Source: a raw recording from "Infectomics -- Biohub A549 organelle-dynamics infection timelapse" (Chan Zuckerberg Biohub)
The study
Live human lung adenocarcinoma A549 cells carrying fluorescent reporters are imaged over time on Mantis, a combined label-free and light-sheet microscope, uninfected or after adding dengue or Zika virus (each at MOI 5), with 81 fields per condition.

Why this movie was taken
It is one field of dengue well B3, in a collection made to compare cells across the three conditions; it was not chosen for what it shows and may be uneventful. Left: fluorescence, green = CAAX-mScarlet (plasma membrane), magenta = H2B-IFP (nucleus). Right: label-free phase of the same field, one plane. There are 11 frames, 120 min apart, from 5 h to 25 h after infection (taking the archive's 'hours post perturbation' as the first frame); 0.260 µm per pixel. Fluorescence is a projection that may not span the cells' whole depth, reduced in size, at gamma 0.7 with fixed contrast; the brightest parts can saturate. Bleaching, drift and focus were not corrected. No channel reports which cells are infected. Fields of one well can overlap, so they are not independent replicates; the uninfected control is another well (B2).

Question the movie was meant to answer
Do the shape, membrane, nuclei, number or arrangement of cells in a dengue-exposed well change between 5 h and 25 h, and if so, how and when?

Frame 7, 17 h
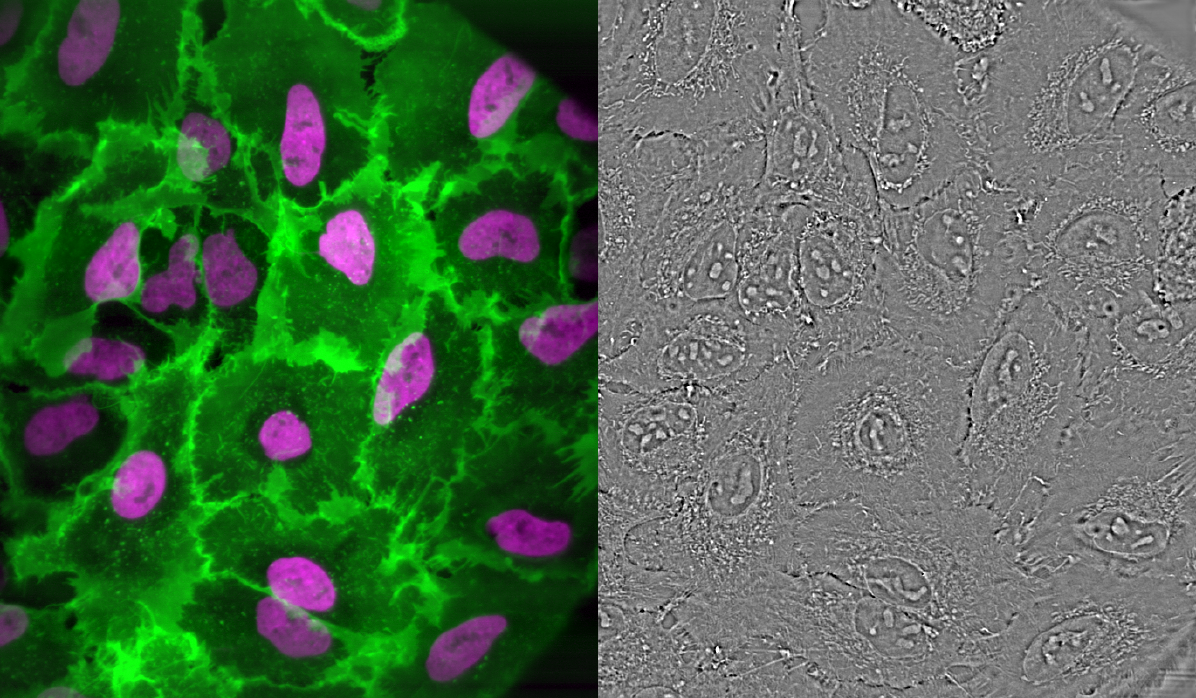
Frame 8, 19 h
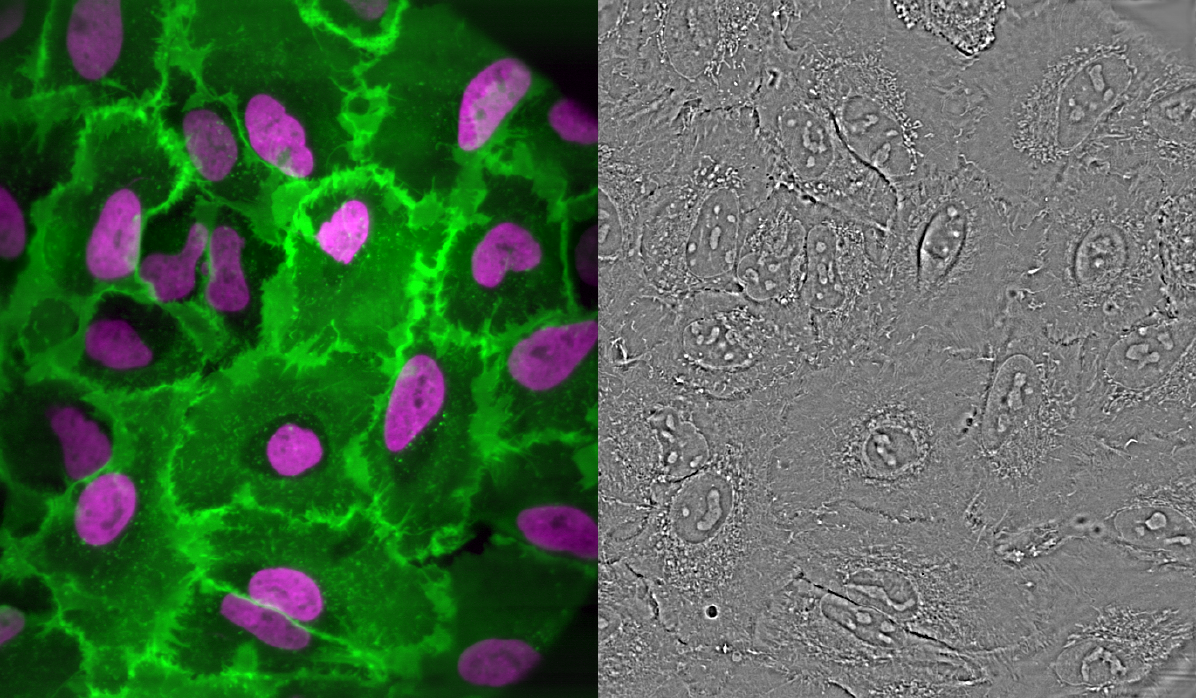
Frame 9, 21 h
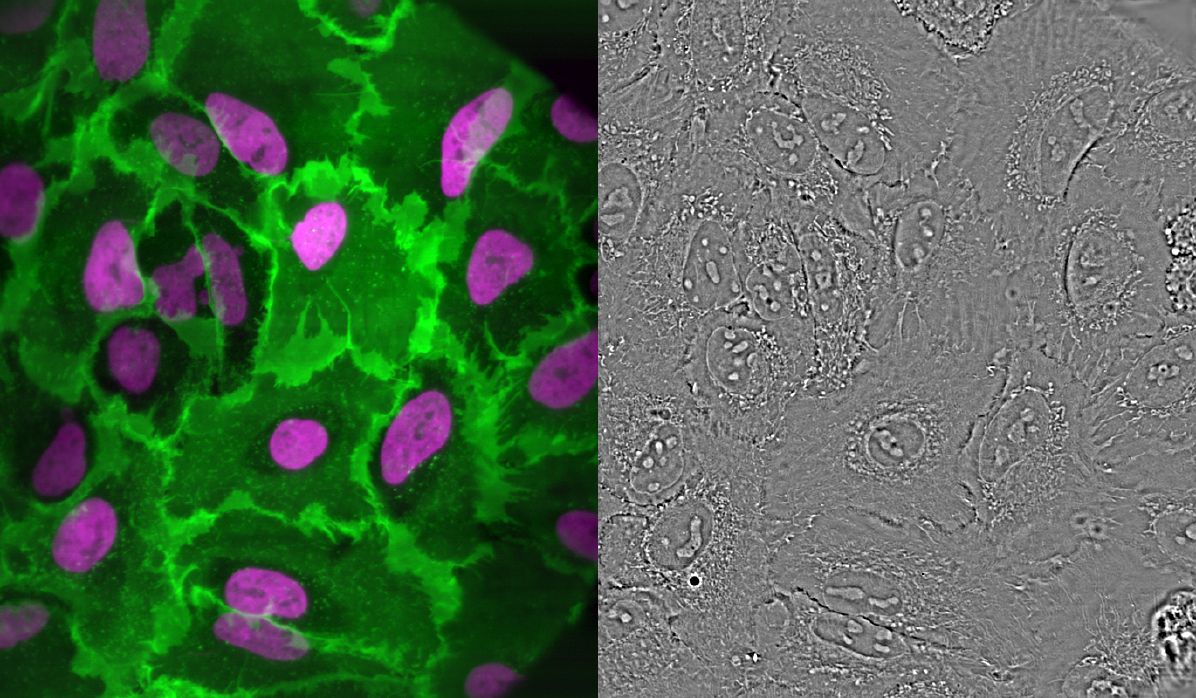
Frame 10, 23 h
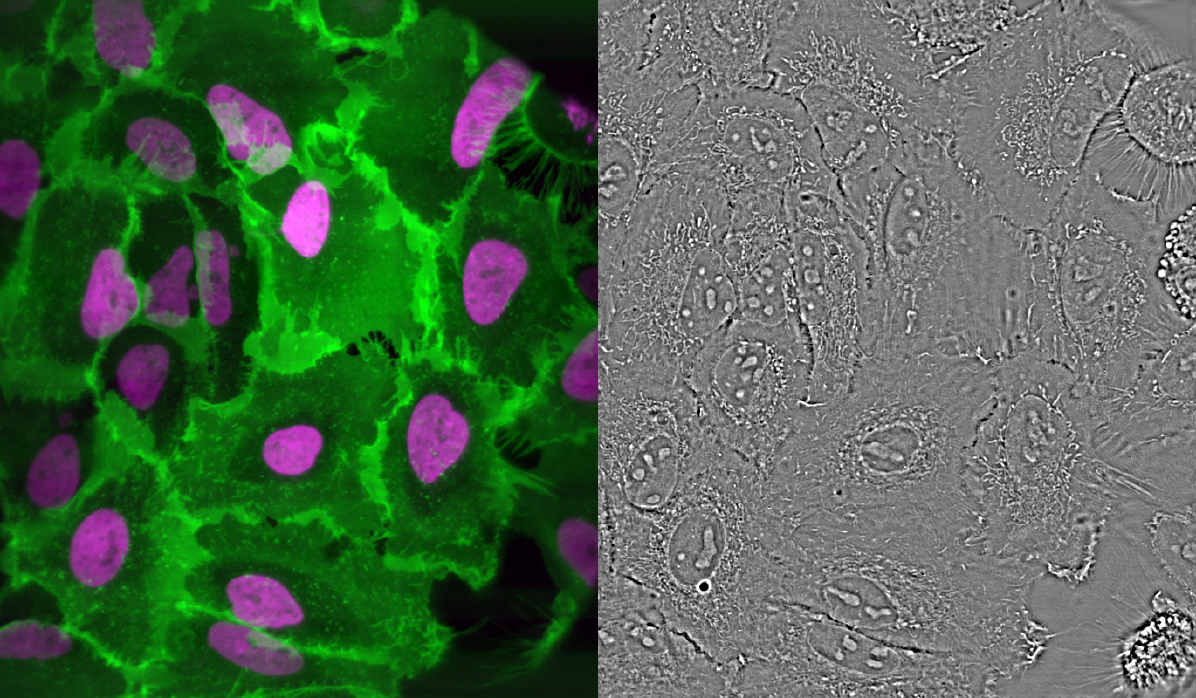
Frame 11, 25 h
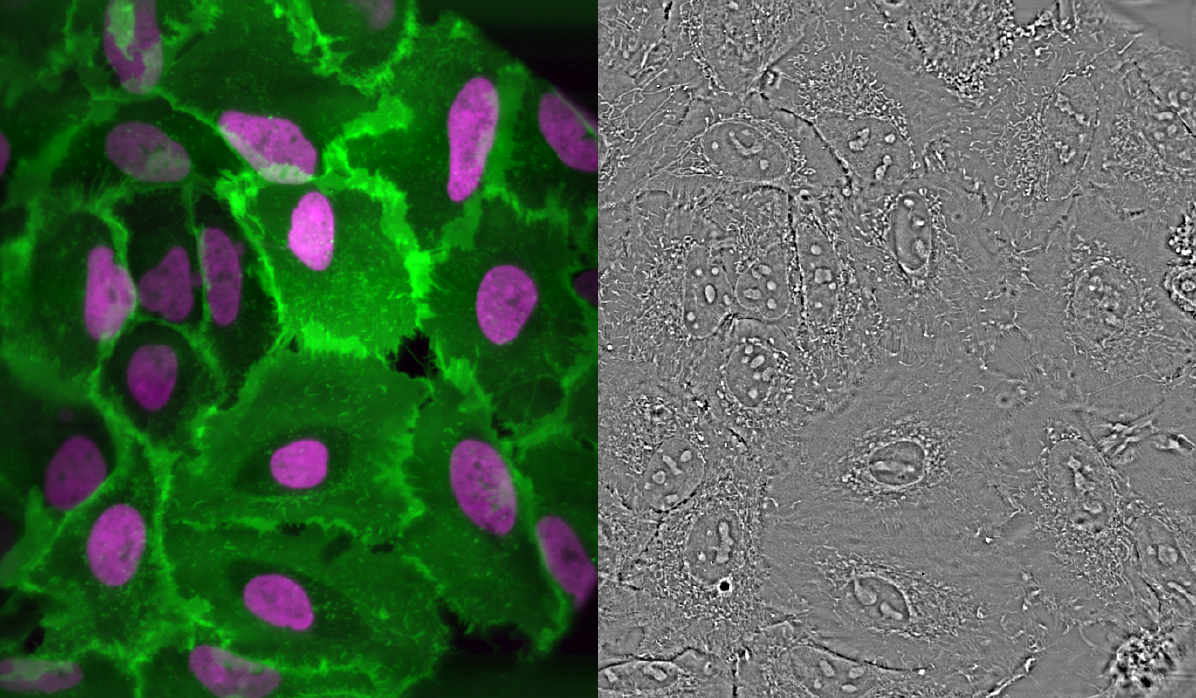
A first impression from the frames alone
The two small H2B bodies may be remnants of the neighbours' broken chromatin bridge, not micronuclei of the new cells. Seen: two small H2B bodies appear at 17 h, one beside each nucleus of the pair and both on the side facing the right-hand older daughter. They lie at roughly similar heights across the corridor that the older sisters' bridge crossed at 15 h, and they appear in the same interval in which the bridge thread disappears. They stay to 25 h without clearly rejoining a nucleus. Known: broken bridges can bead or recoil, and lagging chromosomes give micronuclei. Inference: the notes read the bodies as missegregation in the new cells, but the timing and place also allow bridge chromatin shed or trapped among them. Missegregation remains the simpler reading, supported by the H2B speck off the mitotic cluster at 15 h.

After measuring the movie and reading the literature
Small bodies are probably micronuclei, not bridge remnants
Two small chromatin bodies beside one newly divided pair of lung cancer cells are most likely ordinary micronuclei from that division rather than pieces of a neighbouring DNA bridge; the case is strong for one body and weaker for the other.

Untested first: frames are two hours apart and projected, so the anaphase, the bridge's break and any transfer of chromatin were not filmed. All that follows concerns one division and two bodies.

Two bright sister cells stay joined by a thin H2B thread, 28 µm at 11 h and about 48 µm at 15 h. Between them a dimmer cell is in mitosis at 15 h. By 17 h it has two daughters, each with a small H2B body on its right. Both bodies last to 25 h. The card asks whether they are chromatin from the sisters' bridge.

For the left body the answer is almost surely no. It lies 17.8 µm from the 15 h bridge and 11.4 µm from where a straightened bridge would run at 17 h. It holds 14,400–20,000 units of H2B against about 10,100 for nearly the whole bridge, and it sits on the left daughter's side of the new membrane border.

For the right body the answer is probably no. It begins as a bud of the right new nucleus and later separates. Yet three results go the other way: a straightened bridge would pass 2.3 µm from it; the right bridge stub's tip comes within 3.0 µm of its centre by 25 h; and signal lost below the black point could raise the bridge's true amount to that of the bodies. The stub passes above it at 23 h and no join is seen.

The bridge ends are not lost: the right stub stays on its nucleus in five of five frames. Its middle was unseen at 13 h yet visible at 15 h, and the corridor is clipped to black at 17–19 h, so the projection and display could hide an intact thread.

The best reading is that the new cells made micronuclei of their own chromatin. Specks off the metaphase mass fit this, but hold far less H2B than the bodies; the projection missed over half the mother's H2B then. Interphase budding is a fair rival for the right body, since a third body in this field seems to arise without division or bridge.

Similar bodies occur in both uninfected fields and the Zika field opened (three of five movies), so nothing points to dengue. The nearest paper reports that micronuclei do not follow bridge breakage at once, but come after the next mitosis (PMC7347108); PMC2851613 describes micronuclei appearing just after mitosis from detached chromatids. Nothing new is established.

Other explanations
1. Remnants of the neighbours' bridge (the card). For: same 2-h interval; straight-bridge path 2.3 µm from R; right stub tip converges on R. Against: L is 11–18 µm from either path and holds more H2B than the bridge measured; stubs stay on their own nuclei; R begins as a bud of the new nucleus; at 23 h the stub passes above R without joining. L about 0.02; R about 0.05.
2. Interphase budding for R. For: the nucleus near (82,410) buds at 17 h and the bud is separate by 23 h, apparently without dividing. Against: R is present within 2 h of mitosis. About 0.25 as R's route; still a micronucleus of the cell's own chromatin.
3. A bridge inside the new pair that left L between the daughters. Against: no thread seen between them, though their gap is narrow. About 0.1, overlapping the main explanation.
4. Debris or overlap in projection. Against: each stays beside its nucleus for 8 h with nucleus-like brightness. L about 0.04; R about 0.05.

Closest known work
Nearest opened: PMC7347108 (passages). Same: bridges persist into interphase (median lifetime about 10 h), break by actomyosin force and leave stubs; micronucleation is not an immediate consequence of breakage but follows the next mitosis (52% of 82 daughter divisions). Differs: induced bridges; no neighbour dividing between the sisters.
PMC2851613 (passages opened). Same: live H2B imaging; micronuclei form just after mitosis from bridges or detached chromatids, including ones off the plate; buds form and rarely become micronuclei. Differs: HeLa cells, hydroxyurea.
PMC8505897 (passages opened): bridge breakage with fibre retraction; during mitosis, CRISPR-induced.
PMC13193222 (passages opened): H2B-labelled micronuclei and DNA pass between adjacent cells through nanotubes, told apart from chromatin bridges. Differs: induced instability, two-colour labels.
PMC7502055 (not opened; abstract): most micronuclei persist.
Left as new: nothing established. The arrangement (a cell dividing across a neighbours' bridge) was not found in a limited search, n = 1.

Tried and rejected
Watershed areas of the bodies were unstable, replaced by fixed apertures and line widths, with 200 empty apertures as control. An automatic small-object scan missed the main movie's own bodies because they touch nuclei at that threshold, so absence by that scan is not evidence and no micronucleus frequencies are given. The earlier claim that bridge path and amount argue against both bodies was narrowed after the straight-bridge and clipping tests. A join of the right stub to R was looked for and not seen. No paper was found on bridge chromatin shed into a dividing neighbour or on dengue-induced micronuclei.

